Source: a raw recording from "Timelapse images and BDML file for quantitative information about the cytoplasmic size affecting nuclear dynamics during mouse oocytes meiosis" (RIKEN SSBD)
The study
The authors film live mouse oocytes with normal, experimentally halved or doubled cytoplasm through meiosis I by 3D confocal time-lapse, to test how cytoplasm size bears on the acentrosomal spindle and chromosome alignment.

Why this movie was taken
It is one of a set made for kinetochore tracking (from the file name), here in an oocyte with halved cytoplasm. Magenta: chromosomes (H2B-mCherry). Green: kinetochores (2mNeonGreen-CENP-C). The spindle is unlabelled and may be seen side-on, tilted or end-on. Single panel, 27 µm field around the chromosomes, smaller than the cell; 0.104 µm per pixel. 121 frames, 3 min apart, 0 to 360 min from the first frame shown; time of nuclear envelope breakdown is not recorded, and only part of meiosis I may be covered. Each frame is a maximum projection of 17 planes 1.5 µm apart, lightly smoothed, with fixed contrast, so depth is lost. Segments were joined and reversed to play forward (direction inferred). Black edge strips are probably drift-correction padding.

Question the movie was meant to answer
How do chromosomes and kinetochores move and become arranged over time in an oocyte with halved cytoplasm?

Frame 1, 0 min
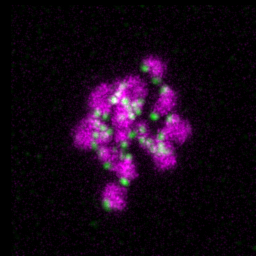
A mouse oocyte entering meiosis I carries 20 bivalents, each a pair of homologous chromosomes held together by crossovers and arm cohesion. Each homologue's two sister kinetochores normally act as one unit, so about 40 CENP-C spots are expected. CENP-C is an inner-kinetochore protein, so it marks kinetochores whether or not microtubules are attached. The oocyte has no centrosomes; in other work, many microtubule-organizing centres and chromosome-driven microtubule assembly build a ball of microtubules that slowly becomes bipolar, while bivalents gather around it, biorient and align before homologues separate. Halving the cytoplasm reduces the material supplying that spindle and the space around it, and the movie asks how the kinetochores then become arranged.

The chromosomes are condensed but not aligned, which fits prometaphase I, probably early. H2B marks a loose, irregular cluster about 12 µm across, with one bivalent or small group outlying at each end. Many kinetochores face the cluster's interior while the chromosome arms bulge outward, as expected if kinetochores engage a central microtubule mass, though the spindle is unlabelled and projection can mislead. A few chromosomes show a kinetochore at each end, suggesting early stretching, but there is no common axis or plate yet.

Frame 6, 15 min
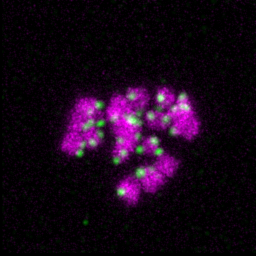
The bivalents are still in prometaphase and are being redistributed rather than aligned. Over 15 min the cluster shortens along its long axis, from about 16 to 12-13 µm with the outliers included, and broadens across it to nearly 15 µm. One outlier steadily draws in beside its neighbours. Between 6 and 9 min, a chromosome parts from a lateral group by about 1-1.5 µm, its kinetochores trailing toward the interior, and by 15 min it lies beside the opposite outlying group. Because neighbours move differently, whole-cluster rotation alone cannot explain this, though tilt in depth may contribute.

Kinetochores on the flanking and outlying groups still mostly face inward with arms outward, which supports the earlier idea of a central microtubule mass. The chromosomes are probably sliding over its surface on kinetochore attachments and arm-directed forces. In other mouse oocytes, such movements gather bivalents into an equatorial belt, but here chromosome-free gaps separate loose groups, with no shared axis or plate.

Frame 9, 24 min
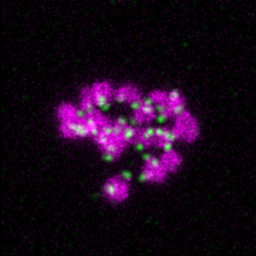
The bivalents are still in prometaphase, and separate groups are now joining into a more continuous arrangement. The lateral group closes the gap to the central chromosomes by 18-21 min, and by 24 min chromosomes surround an opening about 2.5 µm wide with several kinetochores on its rim. This could be an early prometaphase belt around spindle microtubules, seen obliquely, but projection of chromosomes at different depths could also make an opening. The overall spread stays near 15 by 13 µm, so the bivalents are rearranging rather than compacting.

The outlying bivalent behaves differently, parting from its neighbours by roughly 1 µm. From 21 min one kinetochore faces the cluster, while another lies about 2.3 µm away over the chromatin. If they are its homologous pair, the bivalent may be stretched or simply turned into view. Kinetochore attachments are probably still unstable and being corrected, as in other mouse oocytes at this stage. No plate has formed.

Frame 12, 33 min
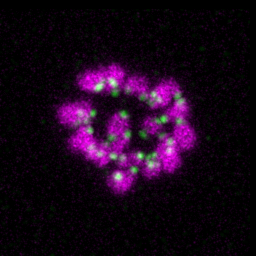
The bivalents are now organising into a ring, which strengthens the prometaphase-belt reading of the small opening at 24 min. From 27 min the opening widens, the lower flanking group draws in, and by 33 min chromosomes encircle a space about 7 by 6 µm, with most kinetochores on its inner rim and arms outward. Overall spread stays near 15 by 14 µm, so bivalents are vacating the middle rather than spreading outward. They probably line the surface of a microtubule mass seen roughly end-on, with arms pushed out and kinetochores held along its side; whole-cluster tilting may also have exposed the ring.

The belt is still incomplete. Two chromatin masses remain inside it in projection, perhaps above or below its plane, and a gap opens between two rim groups between 30 and 33 min. The outlying bivalent meets the rim in that same step, one kinetochore still facing inward, so it is being recruited. An end-on view cannot show whether bivalents are bioriented.

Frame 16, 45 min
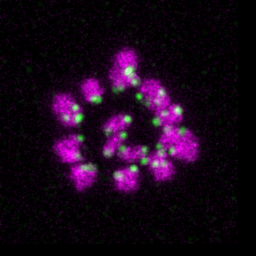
The bivalents remain in prometaphase, but the belt is resolving from clumps into separate units, probably as each moves on its own kinetochore attachments and arm forces. Along the left flank, a bivalent parts from its neighbours by 39 min. Another leaves the upper group and advances about 2 µm along the rim by 45 min, partly filling the gap seen at 33 min. Overall spread stays near 15 µm, with most kinetochores still on the inner rim, and the former outlying bivalent holds its place there.

Inside the ring, the central mass resolves into two narrow bivalents, and a third lies below them. Each has a kinetochore near either end, about 2.3-2.5 µm apart, suggesting homologues pulled in opposing directions, though tension is not measured. Meanwhile, the other inner mass merges with the right rim in projection. The central three probably lie over the microtubule mass, across any end-on axis, so the bivalents are not yet confined to one equatorial belt.

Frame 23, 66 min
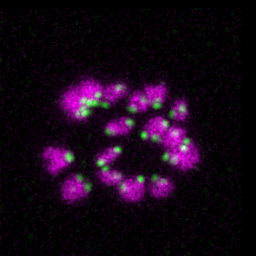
The belt of bivalents is being remodelled, still in prometaphase, with neighbours joining and parting along its rim. Between 48 and 54 min, the clumped upper group spreads along the rim and joins the upper-left bivalents in a continuous arc, kinetochores lining its inner edge. From 60 min this arc bunches, and by 66 min many of its kinetochores crowd together, while a gap of about 3 µm separates it from the left flank. Shared microtubule bundles could draw them together, but overlap in depth could look the same. Overall spread changes from about 15 by 15 to 16-17 by 13-14 µm, so the belt may also be tilting.

Two inner bivalents keep a kinetochore near each end, still about 2.3 µm apart, and stay roughly parallel as they separate sideways. This persistence strengthens the case for opposing pulls, though not for stable biorientation. The third inner bivalent joins the lower rim in projection. Most rim kinetochores still face inward, and no plate has formed.

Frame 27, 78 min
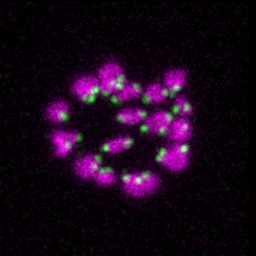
The belt of bivalents becomes more even, still in prometaphase. The upper-left clump opens out from 69 min, and by 72 min several kinetochores form a row along its inner edge, as expected if they share a microtubule surface. By 75 min one bivalent has parted from it and occupies the gap to the left flank, which drops from about 3 µm to under 1 µm by 78 min. The crowding was therefore temporary, either loose bundling or overlap in depth. The belt rounds to about 15.5 by 14 µm, although two lower bivalents merge in projection.

The two inner bivalents keep their kinetochores about 2.3 µm apart and remain roughly 3.4 µm from each other while turning together by 15-20°. They probably sit on a shared microtubule array that is reorienting. Some upper bivalents now show a kinetochore at each end in a similar direction, so a spindle axis partly in the plane is possible, weakening a purely end-on reading. Most rim kinetochores still face inward, and there is no plate.

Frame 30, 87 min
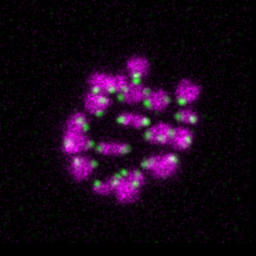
The bivalents are still in prometaphase, but more of them now appear stretched along a shared direction, so opposing pulls on homologues are probably strengthening, though not steadily. The two inner bivalents lengthen together: their kinetochore separation rises from about 2.3-2.4 to 2.8-3.0 µm at 81 min, then eases to about 2.6 µm by 87 min. Because both change together, fluctuating pulls on a shared array or a small tilt in depth could explain it. Both also turn by about 15°, while upper rim bivalents shift in the same rotational sense and lower ones move oppositely, suggesting that the shared microtubule array is turning.

Several rim bivalents now show kinetochores at opposite ends, roughly parallel to the inner pair. This favours a spindle axis lying substantially in the plane over the earlier end-on reading. One upper bivalent parts outward from its group by 84 min and slides along the rim, both visible kinetochores together on its inward side, so it is probably not yet bioriented. Left-flank and lower bivalents draw together, but no plate has formed.

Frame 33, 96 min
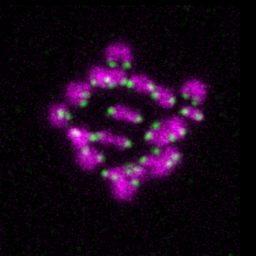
The bivalents are still in prometaphase, but more are adopting a stretched orientation along one common direction, as expected if opposing pulls on homologues are spreading around the belt. In the lower-right group, by 90 min two kinetochores sit on each side, facing toward and away from the interior, and the right-flank group shows a similar arrangement by 96 min. The inner bivalents turn another 10° or so together, and the upper one spans about 3.0 µm between kinetochores.

The upper outward bivalent's kinetochores part from about 0.6 to 1.4 µm by 90 min, then stay near 1.6 µm, with its arms still bulging outward. It is either starting to stretch or turning into view, so it may be approaching biorientation.

The upper clump opens into an arc with bivalents nearly end to end, and a left-flank bivalent separates by 93 min, while the lower groups join. The belt widens to about 17 µm. Bivalents therefore share an orientation before sharing an equator; no plate has formed.

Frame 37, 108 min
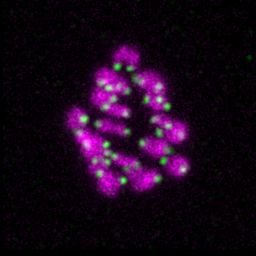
The bivalents now appear to begin congressing, moving along the shared stretch direction toward a common equator, though still in prometaphase. Along that direction the array narrows from about 17 µm to 13 µm, while its other dimension stays near 16 µm. The outermost right-flank bivalent draws in against the upper arc by 102 min, and the left-flank one follows, mainly between 102 and 105 min. Tilting of the belt could foreshorten it, but the lower inner bivalent keeps its kinetochores about 3 µm apart, so tilt alone is unlikely.

An upper-left rim bivalent slides in beside the inner pair, which closes from about 2.9 to 1.9 µm apart, starting a loose stack. The lower group also releases a stretched bivalent in a similar orientation. Balanced pulls on paired kinetochores, helped by arm-directed forces, probably drive this centring. The outward upper bivalent still arches away, its kinetochores fluctuating in separation. A gap of about 2 µm still divides left and right groups, so there is no single plate.

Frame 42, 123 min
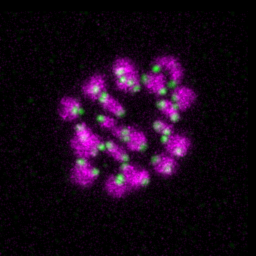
The whole array is probably turning as one unit, still in prometaphase, rather than tightening into a plate. Inner stretched bivalents tilt by about 20-25° in the same sense, mostly after 117 min, as the upper rim swings right and the lower rim left. This fits rotation of a shared spindle, though the oocyte itself may be turning. Measured along the turning axis, the array stays about 14 µm long and 16 µm across, so the congression proposed at 108 min has stalled. The left-flank bivalent that had drawn in parts again from 117 min.

The outward upper bivalent makes the clearest advance: its kinetochores separate from about 1 µm at 114 min to 2.4-2.5 µm by 120 min, lining up with the common axis while its arms arch outward. It is probably biorienting. By 117 min, a right-hand bivalent meets an inner one end to end, closing the left-right gap there, but the two occupy different positions along the axis and a large upper opening remains.

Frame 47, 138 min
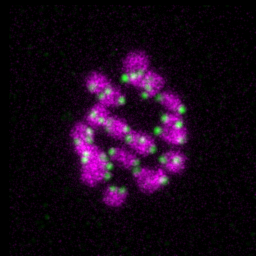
The array has reversed its turn, still in prometaphase. From about 126-129 min the upper bivalents swing left, the left flank moves down and the right flank moves up, and the stretched bivalents tilt back by roughly 15°. A rocking spindle, or movement of the whole oocyte, explains this better than the steady rotation suggested at 123 min. Along the stretch axis the array remains about 14 µm long, so congression is still stalled. Several inner bivalents lie nearly end to end along that axis rather than side by side.

Individual attachments still seem to be changing. One upper-right bivalent emerges from its group, its kinetochores going from about 1.9 to 2.7 µm apart, probably under stronger opposing pulls. The arched upper bivalent instead merges with neighbours, and its kinetochore span is no longer clear, so its biorientation is less certain. The left-flank bivalent rejoins its group by 129 min, while a lower one parts from the belt by 132 min, two kinetochores about 1 µm apart on its inward side, probably not yet bioriented.

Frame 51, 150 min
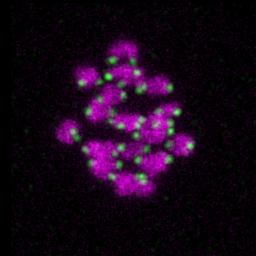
The bivalents are still in prometaphase, but their opposing pulls now look better coordinated: most of those that can be resolved carry a kinetochore at each end, many about 3 µm apart along one nearly common direction. The array continues its latest turn by roughly 20°, while the upper opening narrows, mainly after 144 min, from about 4 µm to a 1.5 µm slit. Its bordering bivalents now lie as staggered rungs. They are probably gathering around the equator, although the belt turning side-on in depth could also close the opening.

The arched upper bivalent's kinetochores part from about 1.2 to 2.2 µm between 147 and 150 min, along the shared axis with arms still bowed outward, restoring the case that it is biorienting. The lower bivalent rejoins its neighbours by 141 min.

A left-flank bivalent moves the other way, stepping 1.5-2 µm outward by 144 min and staying there, both kinetochores facing inward and under 1 µm apart. It is probably not bioriented. With this outlier and staggered rows, there is still no single plate.

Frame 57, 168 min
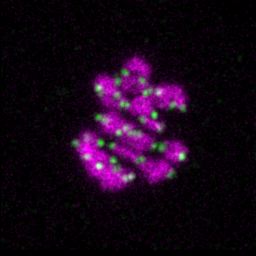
The bivalents resume gathering toward an equator, still in prometaphase, while the array swings back the other way. Along the shared stretch axis it shortens from about 15 to just under 12 µm by 153 min, mostly because the left-flank outlier moves in by over 2 µm in one step. It reaches about 11 µm at 159-162 min and still measures about 12 µm at 168 min. That bivalent then merges with its neighbours, so its biorientation cannot be judged.

From 159 min the stretched bivalents tilt together by about 30°, reversing the earlier turn and supporting a rocking spindle or oocyte. They keep nearly parallel orientations, with many kinetochores at opposite ends, so opposing pulls probably persist through the swing. The arched upper bivalent's span is lost by 159 min but is about 2.1 µm at 168 min, again along the common axis.

The upper slit closes by 159-162 min, yet new gaps between rungs appear by 168 min, perhaps exposed by tilting. Bivalents still lie end to end, so there is no single plate.

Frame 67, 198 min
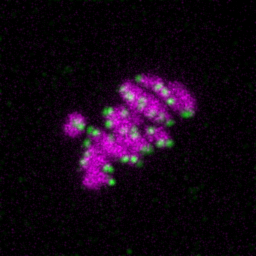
The bivalents now gather into their first recognisable, though ragged, equatorial plate, so the oocyte is probably in late prometaphase I. Along the stretch axis the array narrows from about 12 to 6-7 µm by 189-192 min while staying about 14 µm across. Kinetochores line both flanks, as expected when homologues face opposite poles. These separated rows make foreshortening alone an unlikely cause, and place the spindle substantially in the plane. Balanced pulls and arm-directed forces probably centre the bivalents.

The outermost upper bivalent, probably the arched one, still has both kinetochores inward and about 1.6 µm apart at 177 min, then joins its neighbours by 183 min. The lower opening closes by 189 min.

The plate then swings, mostly after 192 min, probably with the spindle or oocyte. By 198 min one bivalent has just cleared its left flank, its centre about 2 µm beyond the plate edge, its kinetochores close together and facing the plate. It lies out along the stretch axis, so it has probably lost balanced attachment and moved poleward, and alignment remains incomplete.

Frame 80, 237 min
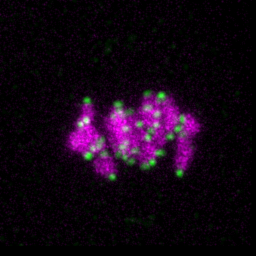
The first plate proves unstable: it loosens, then re-gathers, so the bivalents are still in late prometaphase I. The off-plate bivalent moves quickly outward, opening a clear gap of over 3 µm by 204 min, and by 210 min its centre is 5-6 µm from its nearest neighbours, with its close-set kinetochores still facing back toward them. It is probably pulled toward one pole without an opposing attachment. The return has two parts: between 210 and 213 min a stretched left-flank bivalent extends out toward it and closes most of the gap, and only then does the outlier itself move back, by roughly 3 µm, to lie on the left group by 222 min. That stretched neighbour spans the same direction, so the two probably share microtubule bundles that could guide the return.

At 216 min the rest of the array also splits into groups, with an upper-right and a lower bivalent standing apart. Tilt may exaggerate this. The bivalents draw together again by 225 min, and the shared stretch axis turns by about 45° overall, as if the spindle were rotating.

By 237 min the central group spans about 8 µm along that axis, with kinetochores toward both faces. One right-flank bivalent appears to stretch about 4 µm between kinetochores, suggesting strong opposing pulls. The bivalent beside it still keeps its kinetochores inward, so alignment remains incomplete.

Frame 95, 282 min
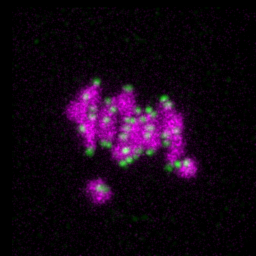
The bivalents rebuild a metaphase-like plate that does not fully hold, while a few remain unaligned, so the oocyte is still in late prometaphase I. At 243-246 min the array is curved and one bivalent stands off its upper-left flank, rejoining by 249 min. By 252-258 min the array straightens into a plate about 15 µm across and 7 µm along the stretch axis in its centre, with kinetochores lining both faces, as expected if most bivalents are bioriented. The plate then tilts by roughly 25°, compacts at its centre by 276 min, and by 282 min loosens into staggered rungs, probably with spindle rocking.

One bivalent repeatedly fails to settle: it lies just below the plate at 252-258 min, touches it by 264-267 min, parts again at 276 min, and is 3-4 µm clear of it at 279 min and still over 2 µm clear at 282 min. Its kinetochores stay about 1 µm apart or closer, so it probably lacks a stable opposing attachment. Another outlier lies at the right edge, merging with the plate and re-emerging. No homologues have separated; unaligned bivalents may be delaying anaphase through the spindle checkpoint, though that is not measured.

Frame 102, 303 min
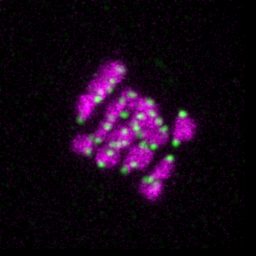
The bivalents tighten briefly and then loosen into parallel rungs, so the oocyte remains in late prometaphase I. They pack closely by 288 min, but from 291 min an upper-left group stands apart, and by 294 min dark gaps divide the rungs. That group lengthens from about 5.5 µm to a rod over 7 µm long by 300-303 min, probably two or more bivalents sliding into line end to end. Many resolved bivalents still carry kinetochores at opposite ends, including two on the right flank spanning about 3 and 3.5 µm. Biorientation is therefore probably widespread, while positioning along the spindle is not secure.

The shared stretch axis turns by about 40°, mostly after 288 min, and both outliers sweep round in the same sense. They probably travel with the same spindle, although whole-oocyte rotation would look similar. The lower outlier first retreats to roughly 4 µm from the array, then returns and overlaps it by 300 min, and by 303 min it is distinct again at the left edge. The right outlier detaches by 288 min, follows the turn toward the lower edge, and by 297-300 min touches the end of a stretched right-flank bivalent. Both keep close-set kinetochores facing the array, suggesting attachments still lacking balanced opposing pulls. No homologues separate.

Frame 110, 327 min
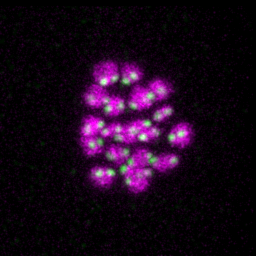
The oocyte remains in late prometaphase I. Its spindle is probably rotating and also tilting toward an end-on view, so the rungs resolve into rounder bivalents spread over about 12 by 14 µm, with no homologue separation. The opening begins by 315 min, while the shared stretch axis turns about 40°, mostly after 318 min. Many kinetochore pairs now lie only 1-1.5 µm apart instead of up to 3 µm; such widespread shortening fits tilt, though weaker opposing pulls remain possible. The earlier plate has probably been partly turned to face us rather than simply breaking up.

Both former outliers are being taken back in. The one that had been lowest now lies at the left edge and rests against the left group by 309 min. The former right outlier, carried round to the lower edge, goes against the general shortening: its kinetochores part from about 1 to 2.4 µm by 318 min, and it joins the lower group by 324 min. It may be gaining an opposing attachment.

The bivalent now standing alone on the right is a different one, from the stretched right flank. Its kinetochores stay about 3 µm apart until 312 min, then close to about 1 µm by 327 min. Tilt probably explains much of this, since its former partner on that flank still spans about 2.3 µm, but a weakened opposing pull is also possible.

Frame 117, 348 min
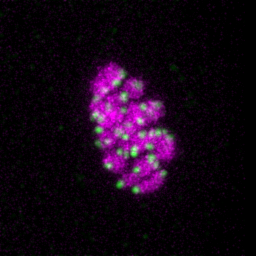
The bivalents re-gather into a compact, plate-like array while the spindle probably tilts back toward the plane of view, so this still looks like late prometaphase I. The array narrows from about 11 to 8 µm while staying about 13-14 µm long, and the dark gaps between rungs mostly close, the last large ones between 345 and 348 min. Kinetochores again line both flanks, although many also lie over the interior. Tilting alone could produce much of this narrowing, which favours reorientation over plate breakdown at 327 min.

The lone right-flank bivalent meets its neighbours by 336 min. Its kinetochores part again from about 1.4 µm at 333 min to 2 µm at 336 min and about 2.5 µm by 342 min, approaching the span it had before the tilt. That recovery fits the same bivalent turning back into the plane with its bipolar attachment kept, though a renewed opposing pull would look the same. It then merges with the array, arms bulging outward. A lower-right bivalent stays stretched by about 2.3-2.9 µm throughout as it swings about 40° by 336-342 min, then joins the lower group, suggesting a durable bipolar attachment. By 348 min no bivalent stands clear of the array, and no homologues separate.

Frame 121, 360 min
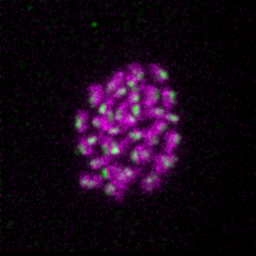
The oocyte enters anaphase I in the last step, with homologues losing their connection across the array almost together. Up to 357 min the bivalents are still joined: the array turns until its rungs lie nearly parallel, with many kinetochores at opposite ends, and widens by over 1 µm between 354 and 357 min as gaps open. By 360 min these thick rungs are replaced by about 40 smaller, dimmer chromatin units over about 11 by 14.5 µm, the number expected when 20 bivalents come apart. Most carry one elongated or doubled CENP-C spot, as expected for single homologues with paired sister kinetochores.

In other mouse oocytes, separase cuts arm cohesin at this point, while Sgo2 protects centromeric cohesin and keeps sisters together (PMC5612927). Two poleward sets are not yet distinct, probably because separation began less than 3 min earlier. A doubled-cytoplasm oocyte of the same set shows the same intermingled stage in a single frame and two clear sets 3 min later, while a normal oocyte and another halved one also end on this kind of break-up. A chance tilt or a bad segment join is therefore unlikely, but segregation itself is not shown here.

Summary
Each bivalent must attach its two homologous kinetochores to opposite poles of an acentrosomal spindle, and balanced pulls, helped by forces on the arms, then centre it. At 0 min the bivalents form a loose cluster. By 33-78 min they encircle an open space, with most kinetochores inside and arms outside, probably a prometaphase belt around unlabelled microtubules. The bivalents crossing the middle stretch first; from 81 min more stretch along one shared direction, with many kinetochore pairs about 3 µm apart by 150 min, so biorientation was probably spreading. Congression began near 108 min, stalled, and produced a ragged plate by 189-192 min. That plate loosened and re-formed (252-258 min and 348 min) while the array rocked and tilted, and a few bivalents strayed until about 303 min, then were taken back in. At 360 min about 40 smaller units, most with one elongated or doubled CENP-C spot, replace the thick bivalents. This is very probably anaphase I onset: a doubled oocyte of the same set shows the same stage 3 min before two clear sets form.

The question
The movie answers this partly. In this halved oocyte, bivalents arrange as a belt (33-78 min), share an orientation before sharing an equator (81-150 min), then form an unstable plate (189-192, 252-258 and 348 min). Kinetochores move from the belt's inner side toward opposite ends of stretched bivalents, while outliers with close-set kinetochores leave and return (198-225 and 276-324 min). Projection and the unlabelled spindle leave attachment, depth and true alignment uncertain, since tilt can mimic congression or loosening. Segregation is not followed beyond 360 min. One normal-cytoplasm recording of the set also shows a belt, straying bivalents, rocking and the same final break-up, so none of these is specific to halving. With single cells, the movies cannot show what halving changes.

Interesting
1. Bivalents near the middle of the array stretch well before those on its rim: two hold kinetochores about 2.3 µm apart from 45 to 78 min, while most rim kinetochores still face inward and late outliers keep close-set pairs. In other mouse oocytes, chromosomes in the inner region of the equator also stretch first, possibly under stronger KIF11-dependent pulls (PMC12457643). I am moderately sure of the order here, less of inner versus outer position, because depth is lost. 3D tracking with labelled microtubules and partial KIF11 inhibition would test it.

2. One bivalent reaches 5-6 µm from its neighbours at 210 min and rejoins them by 222 min, after a stretched neighbour has first extended toward it. Others stray as late as 279-303 min. This could be attachment correction, with the neighbour's microtubules guiding the return. I am confident of the excursion, less of its mechanism. A normal-cytoplasm oocyte shows gaps up to about 4 µm too, but none clear after about 210 min; whether late straying belongs to small cells needs many oocytes. Cold-stable microtubule staining and Aurora B/C inhibition would test the mechanism.

3. The array rocks, reversing its turn several times (123, 138 and 168 min). Its frame-to-frame turning, about 4° per 3 min, is matched in one other halved and one normal oocyte, so a weakly anchored small spindle is not needed to explain it. Spindle or whole-oocyte movement remain possible. Imaging microtubules and cortex, with actin perturbation, would separate these.

